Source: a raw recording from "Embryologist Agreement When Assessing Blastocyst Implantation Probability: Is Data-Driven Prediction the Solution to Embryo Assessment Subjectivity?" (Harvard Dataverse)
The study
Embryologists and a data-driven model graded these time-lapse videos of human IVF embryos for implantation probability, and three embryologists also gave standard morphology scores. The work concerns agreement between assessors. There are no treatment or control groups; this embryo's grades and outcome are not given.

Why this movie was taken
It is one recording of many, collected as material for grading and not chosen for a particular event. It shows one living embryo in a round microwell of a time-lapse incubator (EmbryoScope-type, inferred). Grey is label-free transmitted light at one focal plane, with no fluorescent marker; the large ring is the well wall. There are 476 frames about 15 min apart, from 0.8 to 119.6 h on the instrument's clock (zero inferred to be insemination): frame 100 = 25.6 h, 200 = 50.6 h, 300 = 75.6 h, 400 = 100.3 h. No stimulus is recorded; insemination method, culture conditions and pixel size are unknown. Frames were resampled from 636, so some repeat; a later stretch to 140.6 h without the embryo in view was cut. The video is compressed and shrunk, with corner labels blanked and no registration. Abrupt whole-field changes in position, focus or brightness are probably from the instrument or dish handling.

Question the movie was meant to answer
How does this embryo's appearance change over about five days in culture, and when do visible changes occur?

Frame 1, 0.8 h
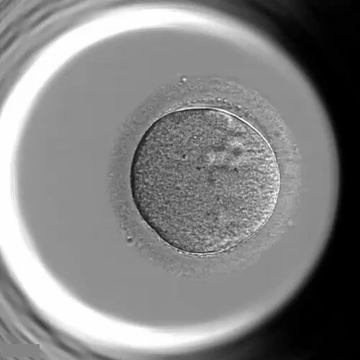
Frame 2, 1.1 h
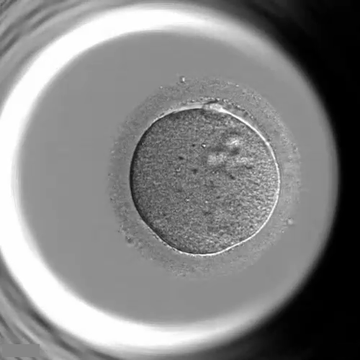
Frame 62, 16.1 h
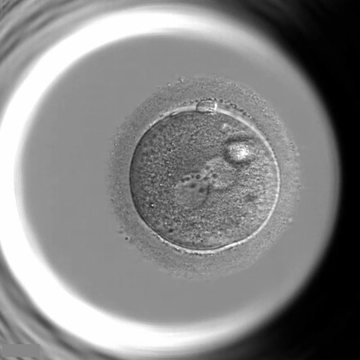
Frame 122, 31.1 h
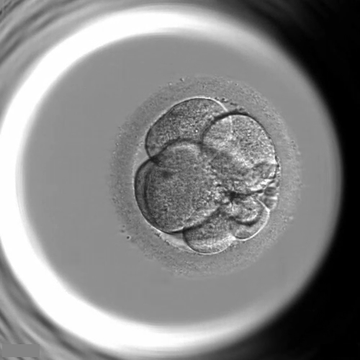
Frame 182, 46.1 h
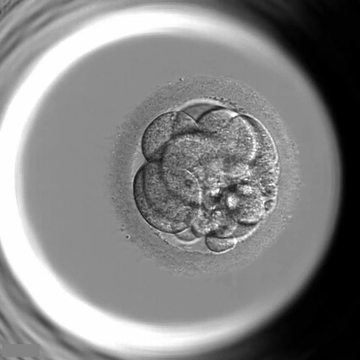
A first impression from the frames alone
One side of the egg hosts the pale body, the fragments, the inner cell mass and finally the hatching gap. Seen: the pale body lies off-centre on one side at 0.8-17.6 h. The first fragments appear on that side at 21.1 h, and a row of small bodies stays against the zona there from 31.1 h to at least 82.8 h. The cavity opens on the opposite flank (88.8 h), so the presumed inner cell mass ends up on the fragment side, and the zona opens on that side by 112.6 h. Debris stuck to the outer zona keeps roughly the same clock position up to expansion, so the coat does not seem to turn much in this plane. Inference: fragment-laden cells may be less able to form pumping epithelium, biasing where the cavity opens, or adherent debris may weaken or tether the zona locally. Chance in one embryo, and rotation of cells inside the coat, are real alternatives.

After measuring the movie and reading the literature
Egg features share one side, probably by chance
In one human embryo the pale spot, first fragments, inner cell mass and hatching gap all lie in a 70-degree sector on the right of a shell that hardly turns, but the cells move inside the shell and none of three other embryos examined shows the whole alignment.

The deciding test, blind angles across all 143 recordings, was not run. Four movies were seen, two of which breach the zona. The whole alignment occurs in one of four, the movie it was chosen from.

The individual sightings are mostly correct. The pale body sits at 34-52 degrees, the first fragments bud at about 0-10 degrees during first cleavage, the cavity opens near 180 degrees and leaves the inner cell mass near 35-40, and the zona gives way at about 306-355. This is a sector of about 69 degrees; three of its four angles were read by eye.

One check favours the reader. Outer-coat texture stayed within 0.75 degrees for about 88 h, and adherent debris stayed on its side. But the cells are not fixed to the coat: optical flow gives a net turn of about 39 degrees clockwise by frame 290, partly undone before cavitation. One focal plane also hides turning in depth and can make separated marks look aligned. The pale body is lost to view at first cleavage, and by 68 h extruded bodies lie on several sides.

Fragments first appear where boundaries between new cells reach the surface, suggesting that division geometry places them; this is inference. In EIBU_1092 the pale bodies and first fragments are on opposite sides. DYYX_1031 opens its cavity away from its fragments, which supports part of the reader's idea. LNCG_640 breaches beside its inner cell mass with few fragments.

Four independent angles would be this close with probability 0.03, which counts against chance. Without the pale body it is 0.11; choosing four from five, six or seven candidates gives 0.11, 0.24 or 0.42. Because the marks were chosen after viewing, I judge coincidence most likely. The embryo's position to the right in its well may also affect where the zona fails.

The useful remainder is local: small bodies lodged at 330-360 degrees overlap the breach, and cells stay tethered there in the collapse before it. Against this, tethers near 240 degrees made no gap. Cause is untested.

Non-random hatching relative to the inner cell mass is known in mouse, as is its distortion by nearby hatching; inclusions have been followed into the human inner cell mass; and fragments are reported to impede cavitation. What remains unreported, in a limited search, is a link between fragment side and cavity or breach direction. The source paper could not be read; its record is silent.

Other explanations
No cause was tested; all likelihoods are judgements.
1. Fragments bias the cavity to the other side (about 12%). For: this embryo and DYYX (2 of 3 movies with fragments, EIBU partial); a review cites evidence that fragments impede cell contacts, compaction and cavitation. Against: extruded bodies surround this morula on several sides before cavitation.
2. Fragments or tethered cells weaken the zona locally (about 10%; 1 of 2 breaching movies). For: row at 330-360 deg overlaps breach at 306-355 deg; tethers there at frame 445. Against: tethers near 240 deg with no breach; LNCG breaches with few fragments.
3. Well geometry sets the gap side (possible contributor, about 20%). For: embryo centre is about 40 px right of the well centre; at frame 444 the zona reaches the dark well edge. Against: LNCG lies nearer mid-well and still breaches; contact is not resolved.
4. Pale-body cytoplasm passes to fragments or inner cell mass (about 3%). For: bright patch about 45 deg in the inner cell mass, frames 362-385. Against: no continuous track; opposite sides in EIBU.
5. Imaging artefact. Drift and repeated frames around the collapse do not account for it. PROJECTION COULD: one focal plane collapses depth, so marks far apart in 3D may look aligned and out-of-plane turning is invisible. Not testable with this file.

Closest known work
Nearest: PMC7015891 (opened in passages): in 1,827 mouse hatching blastocysts the site relative to the inner cell mass is not random, most at 30-60 deg; cites conflicting human reports (near or opposite). Same: hatching site against inner cell mass. Differs: mouse; no zygote or fragment marks.
PMC5383253 (opened in passages): mouse figure-of-eight hatching, 59/74 near the inner cell mass, which is stretched or carried outside; collapse linked in its discussion to a slit in the zona. Same: collapse, breach, distorted inner cell mass. Differs: mouse; no fragment link.
PMC7571684 (opened in passages): refractile bodies followed from human zygote into inner cell mass or trophectoderm. Same: inclusion as a marker. Differs: tracked at 7 focal planes, which was impossible here.
PMC11092204 (opened in passages): fragmentation review, fragments impede compaction and cavitation. Differs: no cavity direction in the passages read.
PMC6521525 (abstract only): blastomere movement after first division in human embryos.
Left as new: only an untested link of fragment side to cavity and breach side, for which I found no paper in a limited search.

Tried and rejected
In-plane zona rotation: not found, with the background caveat given above. Rigid embryo inside the zona: not supported. Texture kymograph as an objective fragment angle: not used, since cell edges and zona-lining granules also score high, so fragment angles remain by eye. Tracking the pale body to the bright patch in the inner cell mass: not possible by inspection. Repeated frames around the collapse: none at frames 440-455.

